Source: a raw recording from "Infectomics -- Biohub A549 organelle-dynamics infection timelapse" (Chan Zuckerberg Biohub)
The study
Live A549 human lung adenocarcinoma cells carrying a fluorescent organelle reporter are filmed on Mantis, a combined label-free and light-sheet microscope, with or without flavivirus. For this marker the archive has 8 uninfected fields and 8 dengue fields (MOI 5).

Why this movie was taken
It is one dengue field of a systematic collection following organelles and infection over time; it was not chosen for what it shows. Top panel: fluorescence, green = SEC61B (endoplasmic reticulum), magenta = mCherry viral infection sensor. From general knowledge, not the record, such sensors are anchored in the ER and are released to the nucleus when cut by the viral protease. Bottom panel: label-free phase of the same field, one plane. 125 frames, 10 min apart, from 4 h to 24.67 h after infection (if the archive's time refers to the first frame); virus was added before filming. 0.189 µm per pixel, each panel about 167 by 113 µm. Frames 2 and 82 are empty (black). Fluorescence is a projection that may not span the whole cell depth, shown at gamma 0.7 with fixed contrast; bright parts can saturate. Bleaching, drift and focus are not corrected.

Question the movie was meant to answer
Do the ER marker, the sensor's location and brightness, and the cells' shape and number change over these hours, in which cells, and when?

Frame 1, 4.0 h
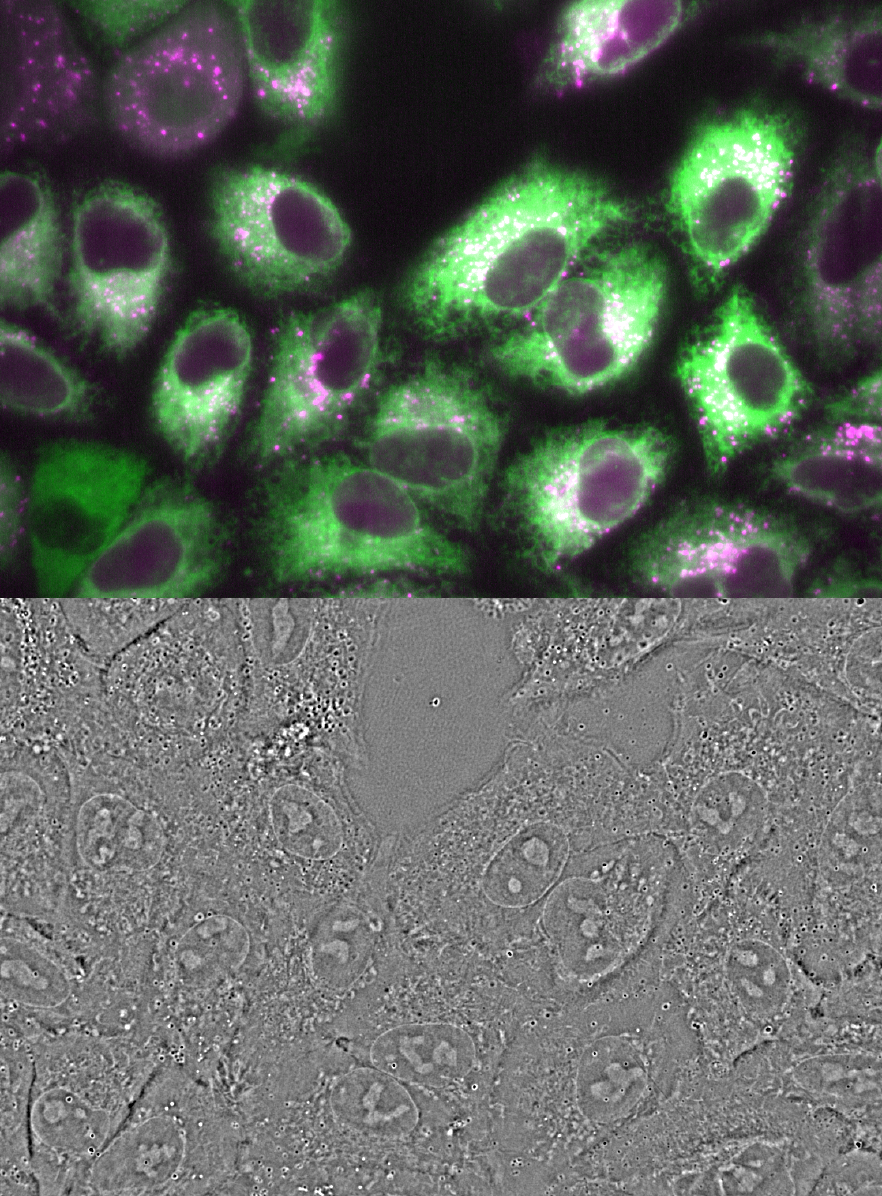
These A549 lung epithelial cells carry two reporters of the compartment dengue depends on. SEC61B, a tail-anchored subunit of the translocon through which new proteins enter the ER, marks the ER membrane: here it outlines the nuclear envelope, is dense beside the nucleus and thins into a lacy peripheral network. From other work, dengue RNA is translated at the ER into one polyprotein, which the viral NS2B-NS3 protease helps cut, and ER membranes are then remodelled into replication sites. The mCherry sensor should report that protease by moving from the ER into the nucleus.

At 4 h the cells look healthy: they are flat and spread in a nearly continuous sheet with one large cell-free gap and a smaller pocket beside it, and phase shows intact nuclei with prominent nucleoli. The sensor forms a weak haze that follows the ER and rims many nuclei, as in a similar reporter, which overlaps its ER marker in uninfected cells (PMC9640912). Much brighter puncta, often clustered by the nucleus, dominate it; these are possibly lysosomes or aggregates, since mCherry survives degradation well. Many nuclei also hold weak sensor signal, a baseline that later rises must exceed, so it is not yet evidence of infection. Expression varies widely: two neighbouring cells carry sensor but little SEC61B, and another has diffuse marker without a network or obvious sensor. Each cell must therefore be compared with itself.

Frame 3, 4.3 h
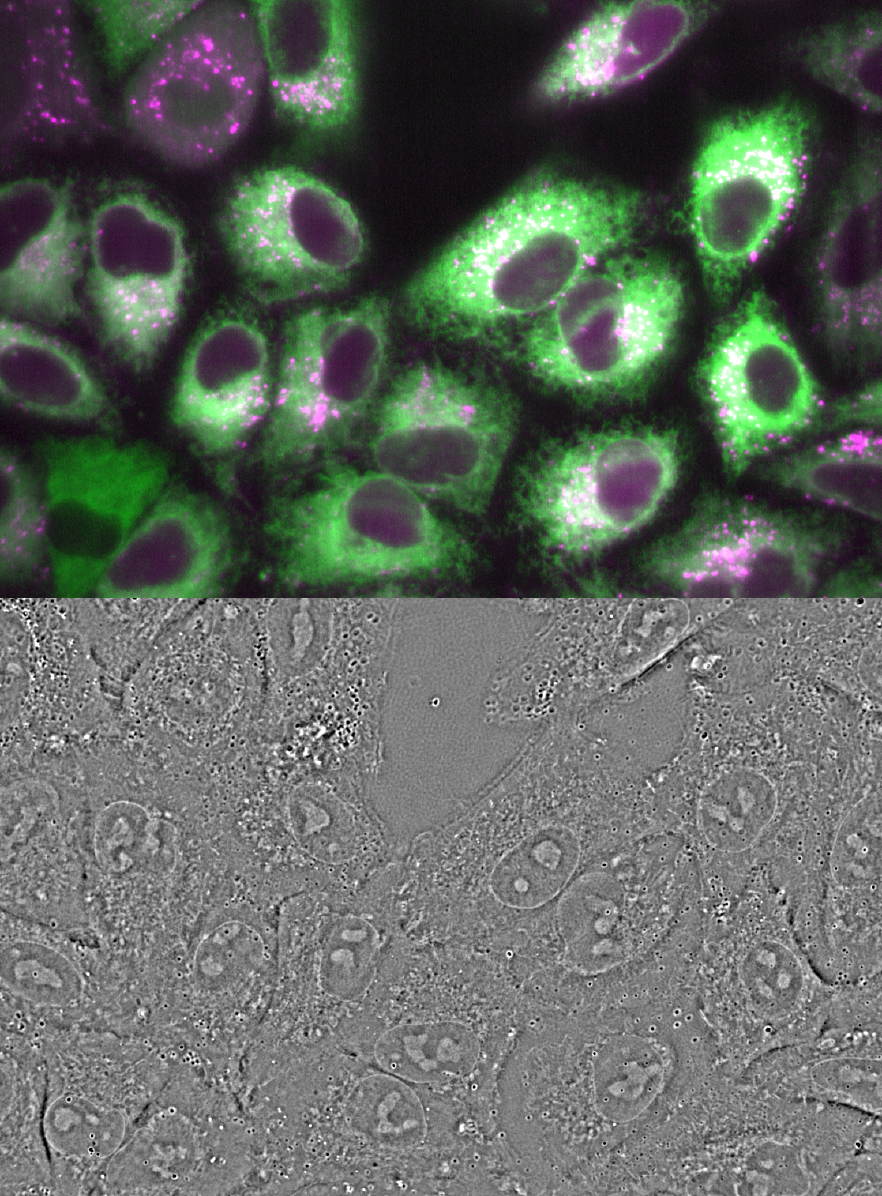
The cells are doing routine housekeeping and crawling, with no sign yet that infection has changed them. Over these 20 minutes the sensor puncta shuffle within each cell but stay cytoplasmic, mostly in clusters beside the nucleus, as expected of mobile vesicles such as lysosomes carried along microtubules. No nucleus clearly gains sensor beyond its own baseline. That fits the timing: at this stage incoming genomes have probably made little protease, although a weak signal could be hidden by the baseline.

SEC61B keeps its perinuclear density and lacy periphery. In one of two touching cells it now forms a sharper band across the nucleus, probably a nuclear-envelope groove or overlying ER; a focus shift could also explain this, so it should not be read as viral remodelling.

At the cell-free gap, phase shows a granule-containing lobe from the upper cell pushing several micrometres into open space, ordinary epithelial spreading. Nuclei and nucleoli remain intact, and no cell has rounded up.

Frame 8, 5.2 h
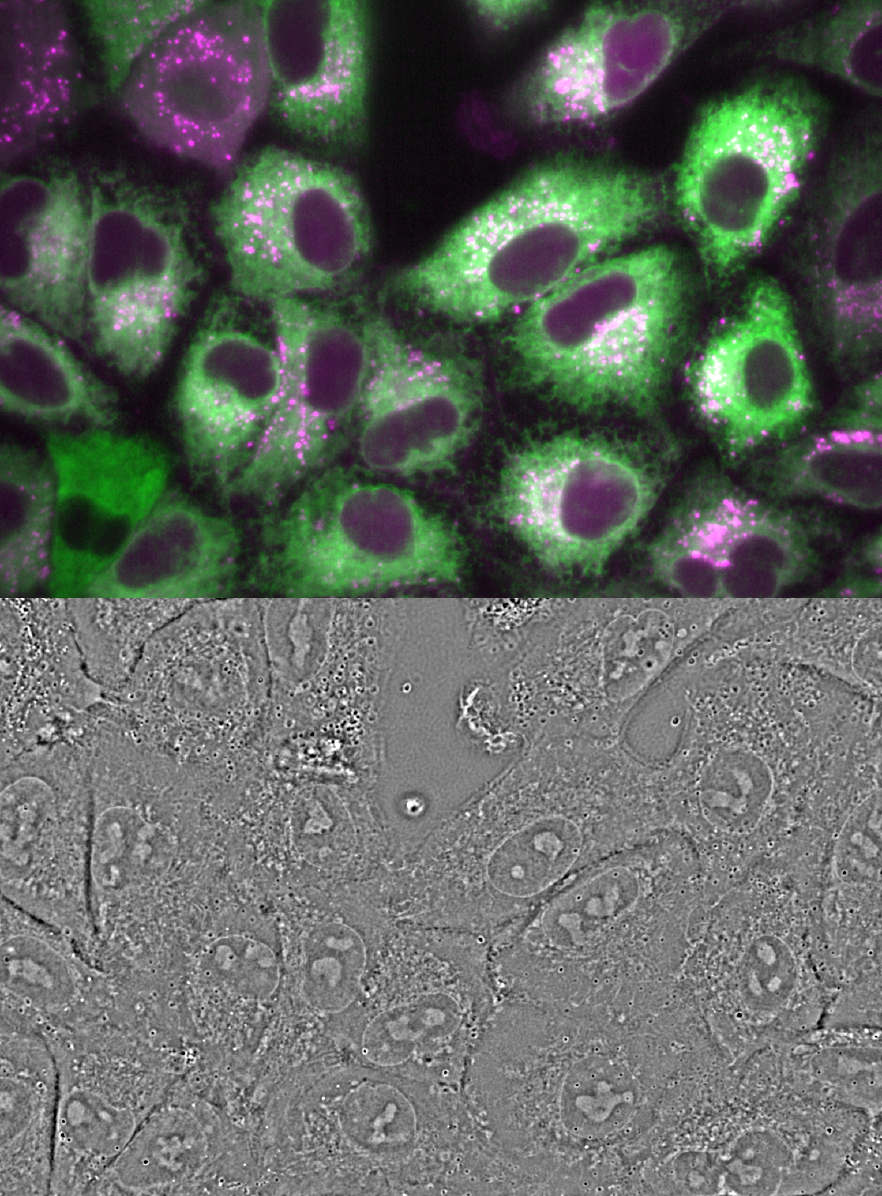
The cells are reshaping themselves and their nuclei as they crawl, while the sensor still gives no sign of viral protease. In the lower of the two touching cells, the SEC61B band shifts toward the nuclear edge and disappears as the nucleus narrows into a bean parallel to the shared border, where phase now shows a sharper boundary. That makes a transient fold or overlying ER more likely than a lasting structure. Its lower-left neighbour's smooth oval nucleus becomes indented along one side by about 5 h. Cytoskeletal forces and crowding probably deform both nuclei; these changes alone do not implicate dengue.

Beside the main gap, spreading cells shrink another open space to a small pocket. Sensor puncta in one left-of-centre cell go from a compact cluster to a string, probably by vesicle transport. No nucleus clearly gains sensor; nuclei stand out slightly more against SEC61B in places, which flattening or focus could explain. Nucleoli persist and no cell in the sheet rounds up.

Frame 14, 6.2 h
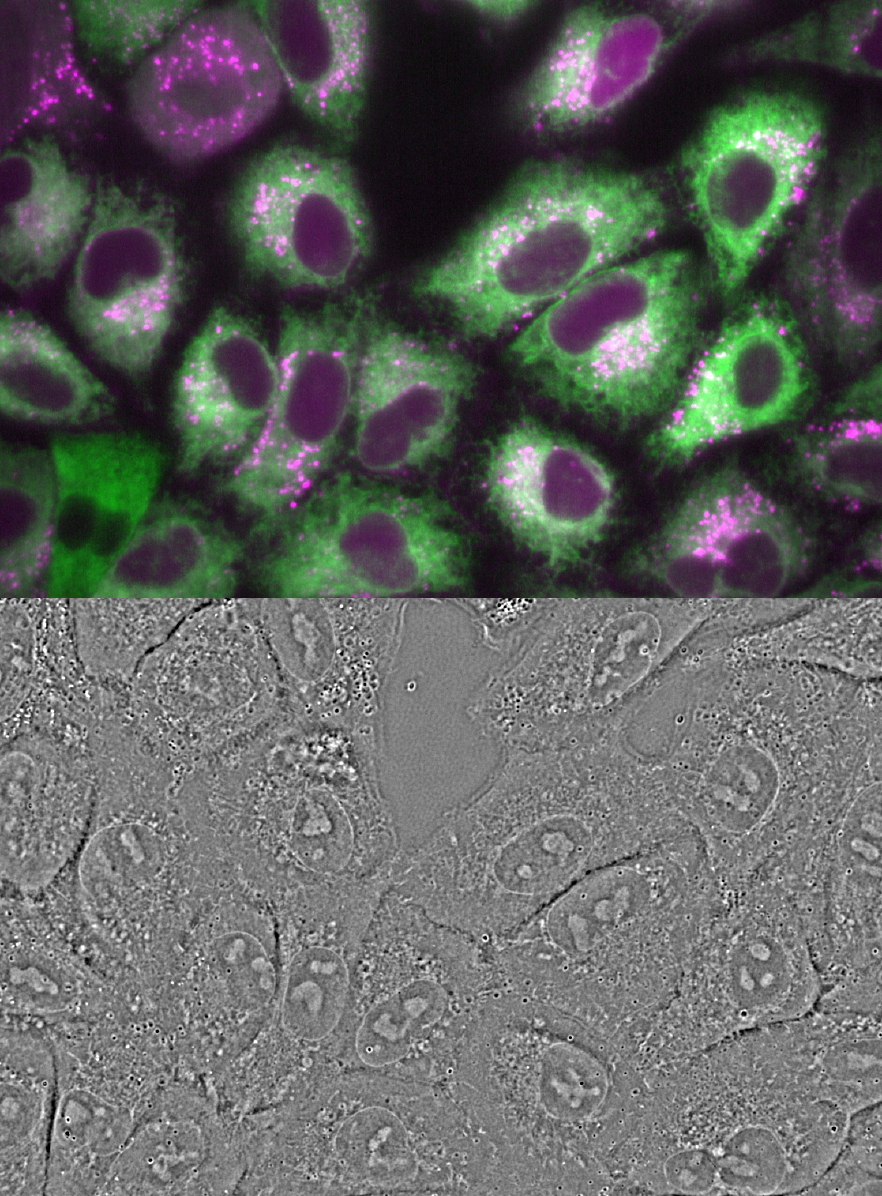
The cells are still remodelling their shape and ER as they crawl, with no convincing sign of viral protease. At the right, the bright SEC61B cell stretches from rounded to tapered after about 5.7 h. ER and sensor puncta extend into its new process, probably carried along microtubules. Its upper neighbour also develops a tail. Below the two touching cells, another cell draws its ER into a more compact footprint while its nucleus narrows. Phase shows that cell still spread with intact nucleoli, so this is not rounding or death.

Nuclear deformation remains reversible: in the left-of-centre group, one indented nucleus becomes a smooth oval, while the lower touching cell's nucleus broadens around its perinuclear puncta.

The cell above and right of the gap has the strongest nuclear sensor signal. It looks somewhat brighter from about 5.8 h, but its nucleus also narrows and loses a fold, so compaction or focus could explain it; it is a candidate to follow. SEC61B looks slightly dimmer in several cells, possibly from bleaching or focus.

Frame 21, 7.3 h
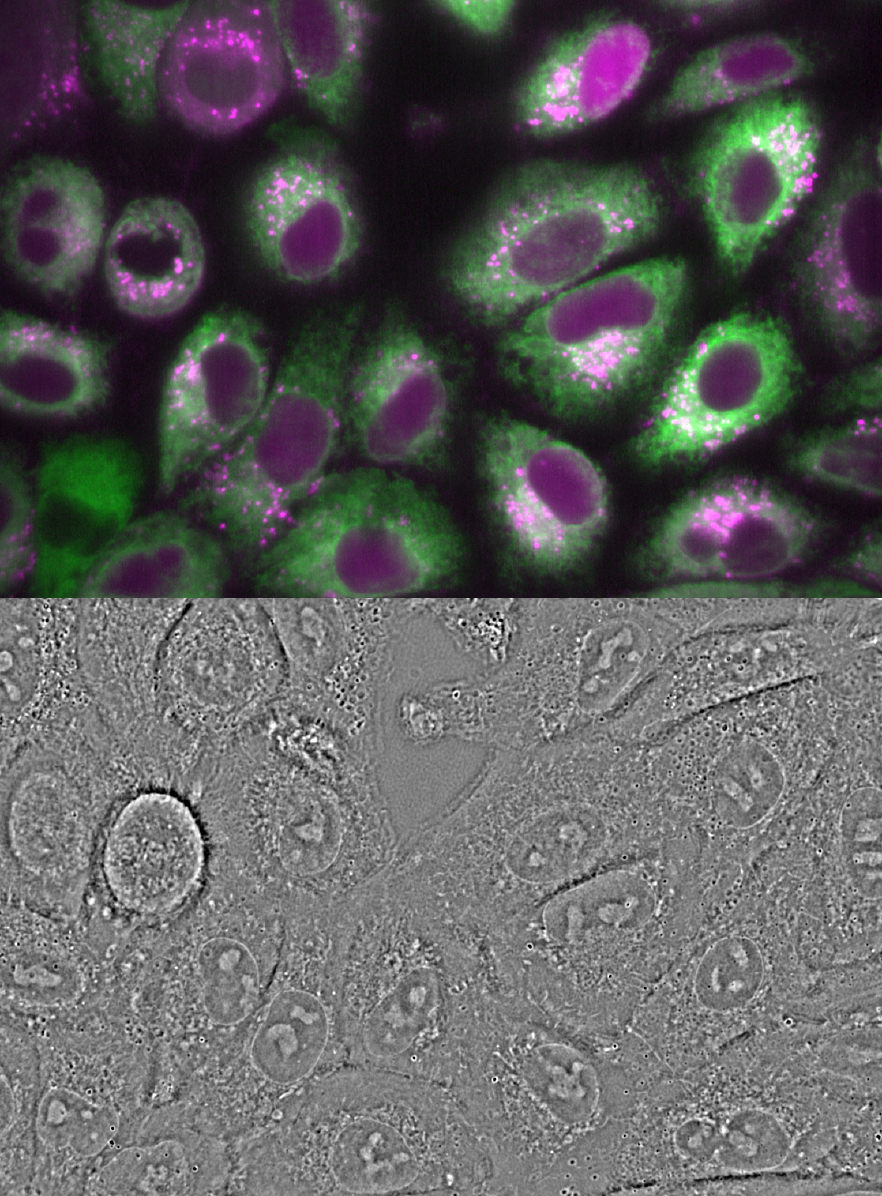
One cell at the left has entered mitosis, so at least this cell can still divide in the virus-exposed culture. It is spread with an intact nucleus at 7.0 h, draws in by 7.2 h as its nuclear outline breaks up, and is round by 7.3 h, held by thin retraction fibres. SEC61B and sensor puncta now ring an irregular central region from which both are excluded, probably condensed chromosomes and spindle. Nuclear-envelope breakdown would release nuclear sensor into the cytoplasm, so its loss here says nothing about protease.

The candidate above and right of the gap strengthens: its nuclear sensor climbs steadily, frame after frame, to about 1.5 times its 6.2 h level, while phase still shows nucleoli. Most other nuclei gain only about a fifth over the same interval, so focus alone cannot explain it. Viral cleavage is now plausible but early; compaction could contribute.

Beside it, an edge cell that was rounded at 6.5 h flattens and stretches alongside, closing the open pocket. A blunt, granular protrusion advances into the main gap.

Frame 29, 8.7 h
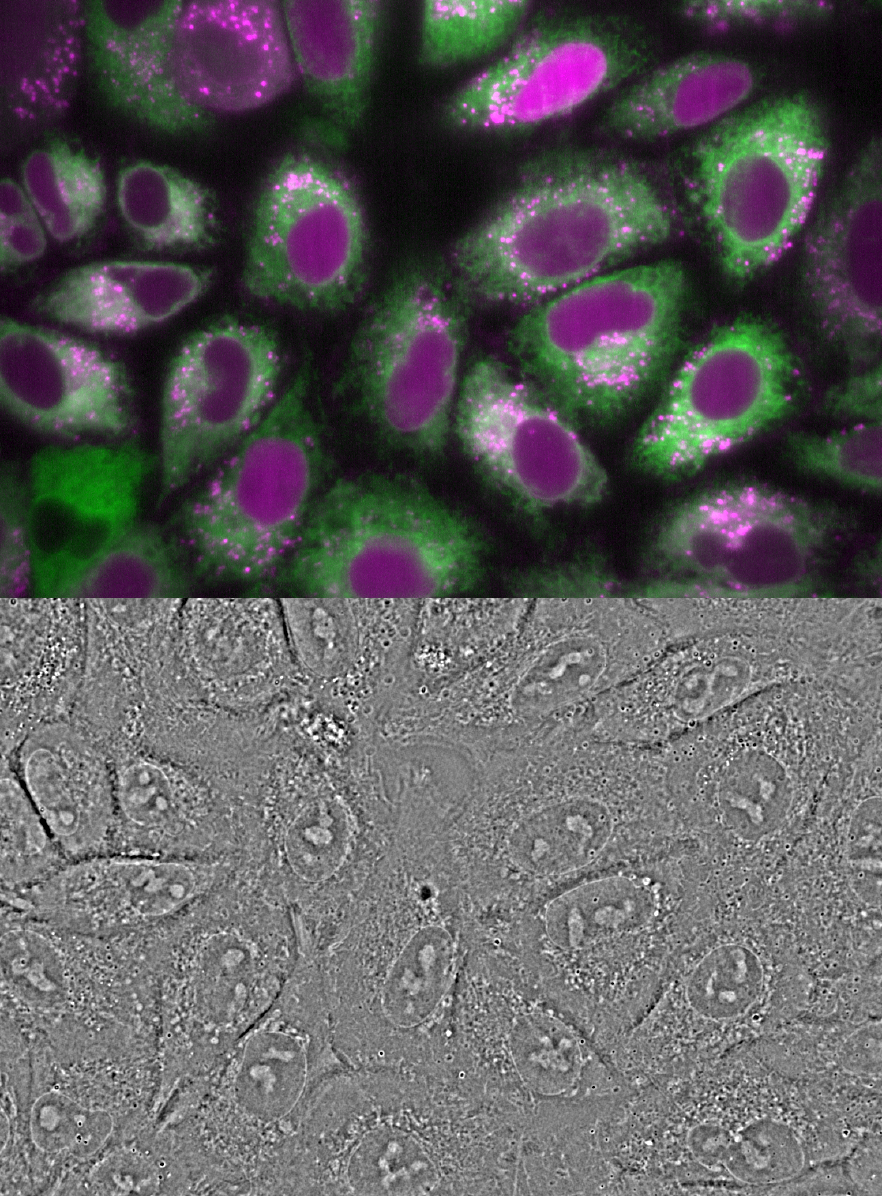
Two neighbouring cells at the left complete division, while the candidate's protease signal strengthens. The cell that was round at 7.3 h has split by 7.5 h, with sensor and SEC61B excluded from its two chromosome masses. By about 7.8 h SEC61B outlines each daughter nucleus, which regains weak sensor signal, probably by re-import of an already soluble pool. Puncta gathered on one side before the split go mostly to the lower daughter, so sensor inheritance is unequal. Its left neighbour rounds by 7.8 h and divides by 8.2 h. Neither division is blocked, though whether these cells are infected is unknown.

The candidate's nucleus is now far brighter than its neighbours' while its nucleoli persist. This continued rise, outlasting shape changes, favours viral cleavage over compaction. It is no longer alone: the nucleus to its right and most central nuclei, still far dimmer, have gained roughly a third to a half since 7.3 h, whereas the lobed-nucleus cell at lower right has not changed. Early cleavage or growing sensor expression could explain these. SEC61B shows no clear collapse or infection-linked rearrangement.

Thin lamellae nearly close the main gap.

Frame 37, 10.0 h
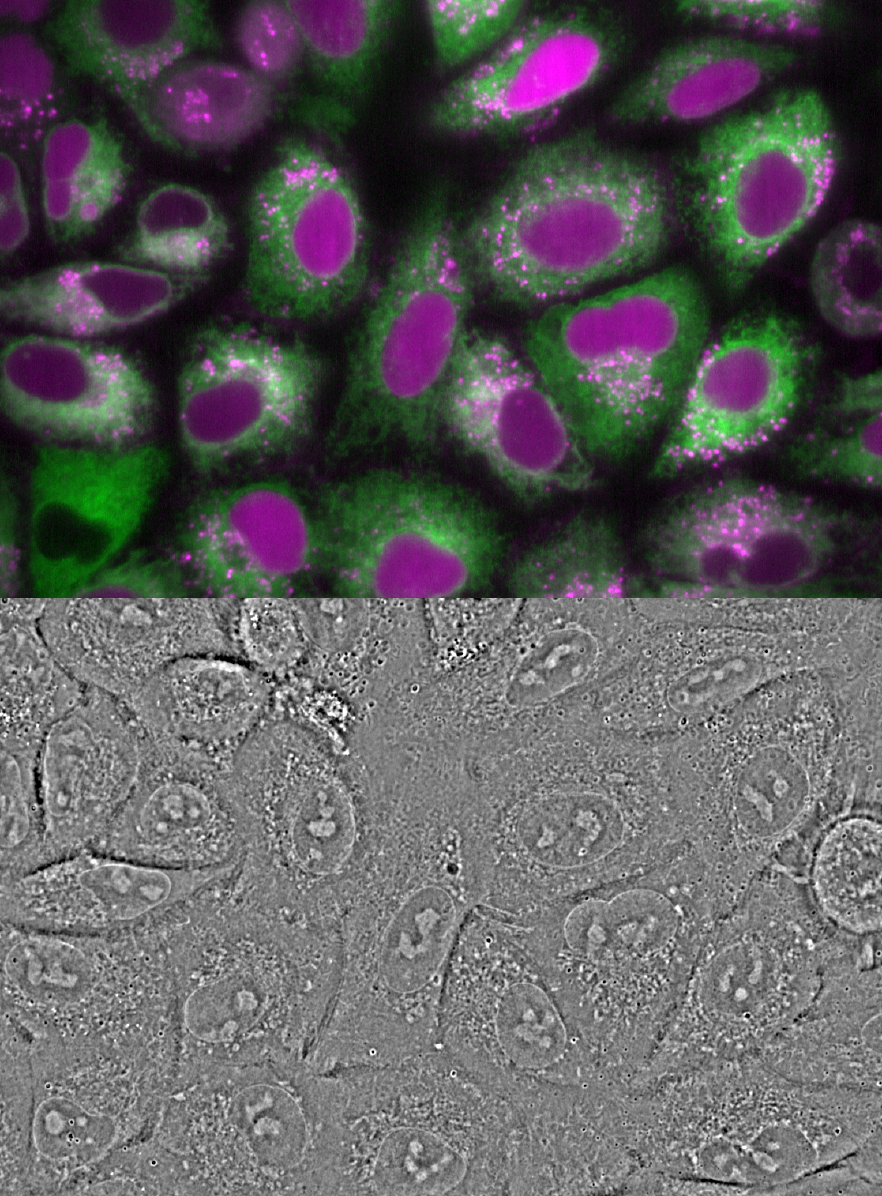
Cell division continues while the sensor diverges further between cells. At the upper left, a sensor-rich, SEC61B-poor cell rounds by 9.2 h and splits by 9.7 h; at 10.0 h its upper daughter is still rounded while the lower one begins to flatten. At the right edge, another cell rounds by 9.8 h, its sensor excluded from an irregular centre and retraction fibres tethering it to the substrate. That fits mitosis better than death, but its division is not yet seen.

The candidate's nucleus stays intensely bright, in part at display saturation by about 9.7 h, so a further rise could be hidden. Most central nuclei, including the lower touching cell's, have roughly doubled since 7.3 h. The small cells at the left, the cell below the touching pair and the lobed-nucleus cell have not, arguing against a field-wide imaging effect. Early cleavage is likely, but growing sensor expression remains an alternative.

The indented nucleus left of centre turns and becomes a smooth oval by 9.3 h, again a reversible deformation. Lamellae have now covered most of the former gap, and SEC61B shows no clear viral rearrangement.

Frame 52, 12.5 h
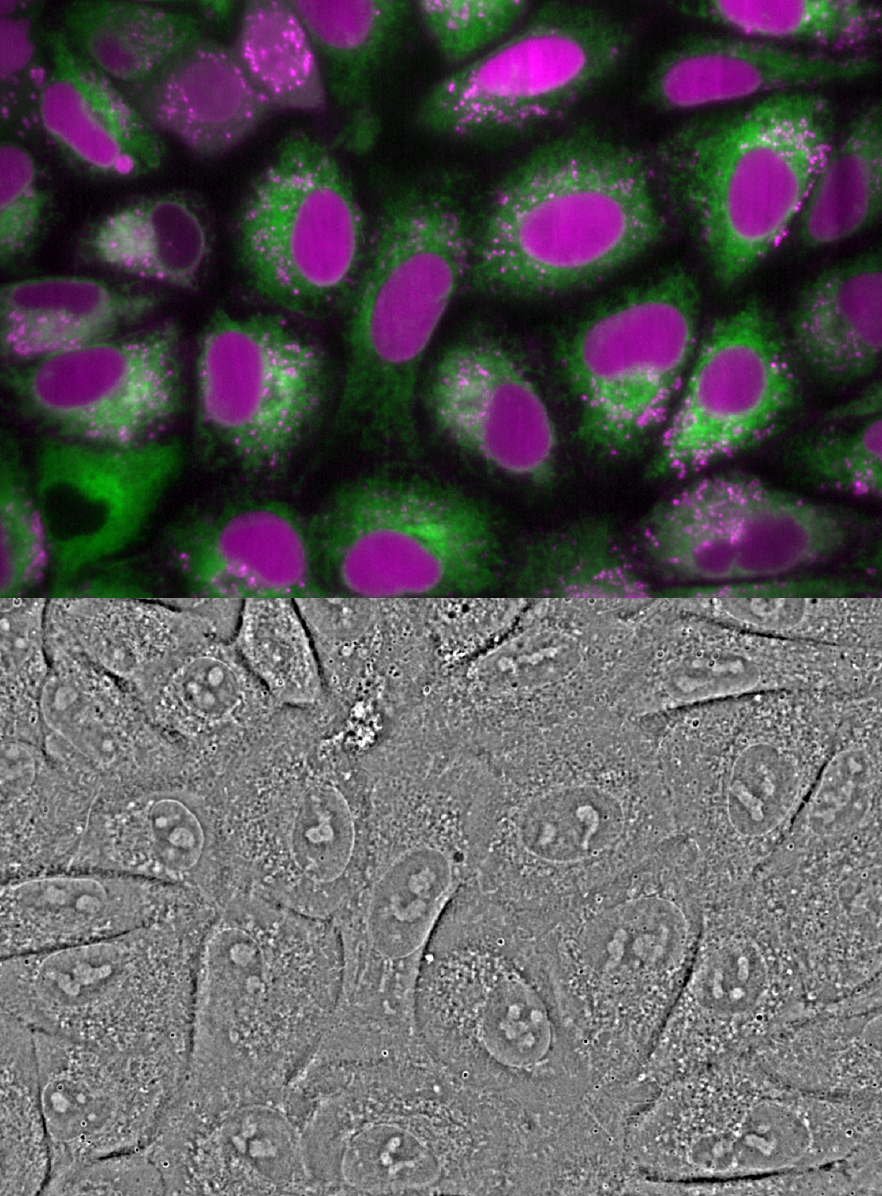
Protease reporting now appears to be spreading through much of the sheet. In the left-of-centre cell, nuclear sensor more than doubles, most clearly from 11.3 h, while the sensor mixed with SEC61B in its cytoplasm fades. The upper touching cell and the cell to its upper right gain about 1.6-fold. The lower touching cell, which rose earlier, has nearly levelled off, and its left neighbour is only starting to climb. Opposite changes within one cell favour cleavage and nuclear import over growing expression, and nuclei in two uninfected fields of this collection stay dark over the same hours. The small cell at the left and the lobed-nucleus cell at lower right stay dim, possibly uninfected or later.

In the lower touching cell, SEC61B condenses into a juxtanuclear patch by 12.5 h, and ER in the bottom-centre cell also brightens locally. This could be early viral remodelling, but normal ER movement remains possible.

Division continues: the right-edge cell splits by 10.2 h and its daughters spread with sensor-filled nuclei. At the upper left, a spread SEC61B-bearing cell rounds by 10.3 h and is about half that size by 10.7 h, its nucleus re-forming, so it probably divided with its sister out of view. A sensor-filled body beside one nucleus there is probably a micronucleus or bleb. Nucleoli persist and the sheet stays attached.

